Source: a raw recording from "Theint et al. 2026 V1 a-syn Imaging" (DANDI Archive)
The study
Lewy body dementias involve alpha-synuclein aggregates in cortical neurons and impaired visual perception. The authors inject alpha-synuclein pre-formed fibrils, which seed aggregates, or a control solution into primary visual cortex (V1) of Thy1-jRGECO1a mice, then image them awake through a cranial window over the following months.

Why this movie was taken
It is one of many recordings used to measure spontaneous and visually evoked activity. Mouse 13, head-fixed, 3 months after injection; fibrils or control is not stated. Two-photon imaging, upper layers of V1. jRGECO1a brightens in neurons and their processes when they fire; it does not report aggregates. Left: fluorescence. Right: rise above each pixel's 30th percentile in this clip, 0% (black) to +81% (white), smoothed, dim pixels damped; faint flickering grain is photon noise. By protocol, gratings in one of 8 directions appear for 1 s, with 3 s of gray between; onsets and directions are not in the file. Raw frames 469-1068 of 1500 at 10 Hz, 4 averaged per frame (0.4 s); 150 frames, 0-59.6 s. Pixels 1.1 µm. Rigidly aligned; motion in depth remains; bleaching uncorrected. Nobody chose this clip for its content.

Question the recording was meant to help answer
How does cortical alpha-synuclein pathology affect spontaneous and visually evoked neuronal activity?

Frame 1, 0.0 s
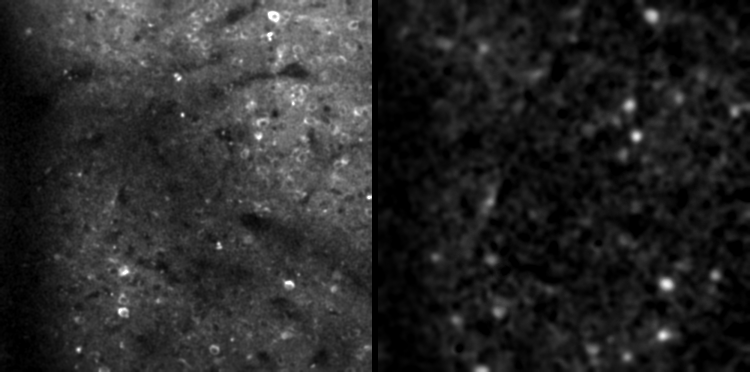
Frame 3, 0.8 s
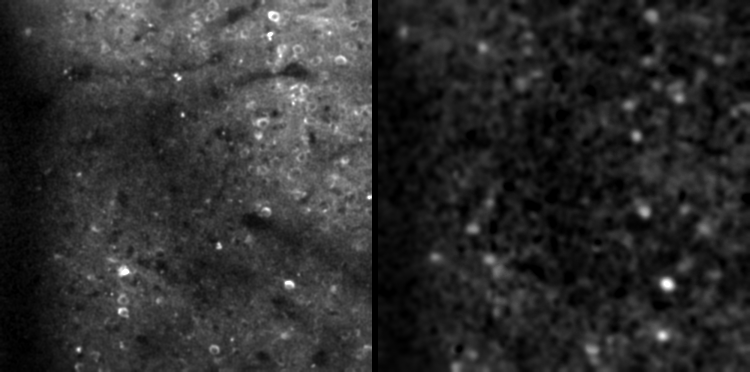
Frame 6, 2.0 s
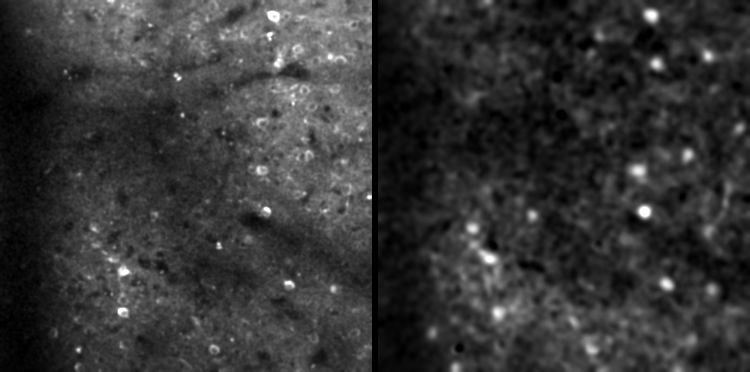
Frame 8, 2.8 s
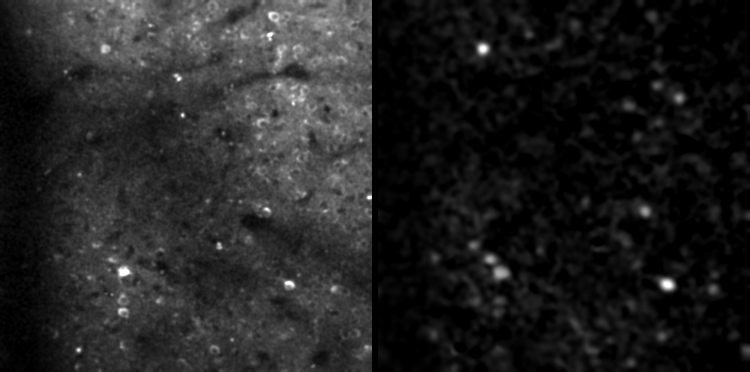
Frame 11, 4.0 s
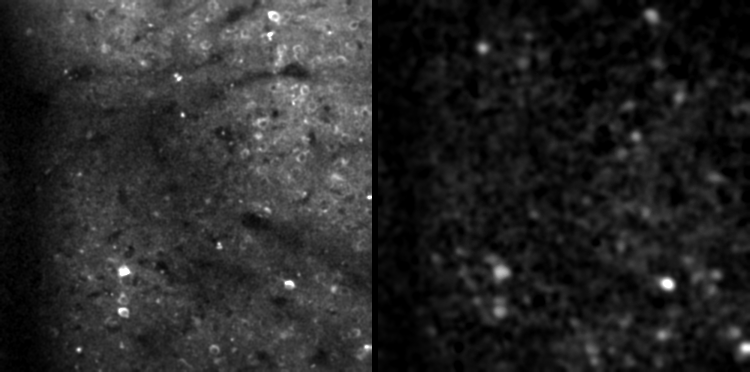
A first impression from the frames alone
Very bright cells run out of phase with the network, and their dark episodes recur after 32 s. Seen: the upper cell is lit in quiet or weak phases (2.8-4.0, 8.4, 11.6, 23.6, 35.6, 47.6 s) and at 54.4 s is the clearest spot in a nearly silent field. It is a dark hole at 13.6 s and probably again at 45.6 s, while the lower cell is lit both times. The lower cell is a hole at 22.0 s and at 53.2 s, close to eight cycles later, and also at 37.2 s. The notes read these holes as local focus shifts. Recurrence with the cycle instead allows direction-dependent suppression of tonically active, high-calcium cells: a 30th-percentile baseline would reveal pauses. The rise panel shows no negative values, so a hole means at or below that baseline, and some contrast comes from raised neuropil around it.

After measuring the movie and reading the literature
Two bright cells dim for particular gratings
Two very bright cells in one patch of mouse visual cortex dim at particular points of a repeating sequence of eight moving patterns; for the lower cell this is reliable, for the upper cell less so, and stimulus-driven dimming of ongoing cells is already known.

What counts against the claim comes first. No stimulus log, depth stack or second channel exists, and the clip holds fewer than two full passes through eight stimuli. The field's activity pattern recurs at eight cycles (0.238) but not at four (-0.045), so an orientation account is not shown. The upper cell's dips do not survive extrapolation of its own trend. Both cells correlate positively with the field, so they are not out of phase with it.

What remains is real. Two very bright neurons at the lower left dim in absolute fluorescence. The lower cell falls in 4 of 15 cycles, 16 s apart, and rises in the other 11, by up to 46%. The upper cell falls most clearly in two cycles 32 s apart, by 23% and 25%, while the lower cell rises 26% and 21%. Across 7 pairs of cycles 32 s apart the responses correlate 0.98 in the lower cell and 0.73 in the upper. Both were picked because of their dips, so p values are optimistic. Equally large drops follow many stimuli; it is the timing that differs.

Could processing make this? The right panel's holes depend on a baseline taken from this clip, but the dips are in the left panel. Averaging four frames cannot create dips at stimulus times. Pixels that never clip agree. A single optical plane does admit depth motion, yet surrounding structure is ordinary at the dips (0.888-0.922, mean 0.918), steady puncta do not account for them, and one cell brightens as the other dims. The short excerpt limits repeats.

The best account is that particular gratings lower ongoing calcium in the lower cell (0.85) and perhaps the upper (0.55). Whether direction or orientation matters, and whether inhibition grows or excitation is withdrawn, is untested.

Does it generalise? Three of 110 ROIs here meet a strict criterion (p 0.038), including these two, the brightest, and one of the dimmest. Of 5 other movies, 1 shows an excess (4 of 112), and none links it to brightness.

The nearest paper opened reports mouse V1 cells, mainly VIP, suppressed below baseline by gratings of all directions and ascribes this to high spontaneous activity. What is left is one Thy1 cell whose suppression is selective, itself expected from established knowledge. The source paper could not be opened. Treatment of this mouse is unknown, so nothing here bears on alpha-synuclein.

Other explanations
1) Local depth shift, about 7%. For: motion in depth uncorrected; each cell's shape correlation falls to 0.87-0.97 at dips. Against: structure around the cells, with both cells masked, is ordinary at dips (0.888-0.922, mean 0.918, minimum 0.816), does not single out the dip classes, and correlates negatively with both cells (-0.27, -0.38); four bright puncta change by at most about 7% and regressing them out leaves repeat r 0.77 (U) and 0.99 (W); W rises while U falls.
2) Continuing decay of spontaneous activity, with no stimulus effect. W about 8%; U about 35%, because U's dips do not survive trend extrapolation.
3) Withdrawn excitation rather than inhibition: inseparable with calcium.
4) Saturation or display baseline. Display excluded (raw dips; unclipped pixels agree). Detector saturation untested, but it flattens peaks. About 2%.
5) Raised neuropil around an unchanged cell. Excluded: raw intensity falls.
6) Behaviour locked to stimulus: cannot alone give opposite signs; about 3%.
7) Optical spill: a ring between the cells correlates with U 0.59 and W 0.51, but U with W only 0.11.

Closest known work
Nearest opened: PMC7591255. In mouse V1, high-contrast drifting gratings of all directions suppress many VIP neurons below baseline, attributed to their high spontaneous activity; it says 1-5% suppressed-by-contrast neurons have long been reported and that such suppression was rare in the other Cre lines. Same: grating-driven decrease in ongoing activity. Different, and all that is left as new: one Thy1-jRGECO1a cell (W) that is excited in 11 cycles and falls in 4, selectively.
PMC6181368 (opened): Thy1-jRGECO1a mice, tuned increases in V1; no suppressed cells in passages read.
PMC8643497 (opened), PMC4175007 (opened), PMC10684504 (opened): nothing matching in passages read.
PMC6948932 (not available).
Null-stimulus suppression of maintained firing in V1 is established knowledge, not checked in a paper here.

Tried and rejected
Anti-phase with the network: positive correlations. Orientation tuning with orthogonal nulls: withdrawn, no field-wide similarity at four cycles. 'The only two of 110': withdrawn, a rerun with slightly different selection gave three. Automatic response window that chose the off-phase: discarded. Field-wide excess of direction-specific drops: 27 against 24.8 by shuffling here. Class effects in neuropil and puncta: none. Cell matching to later months: not attempted because fields look different.

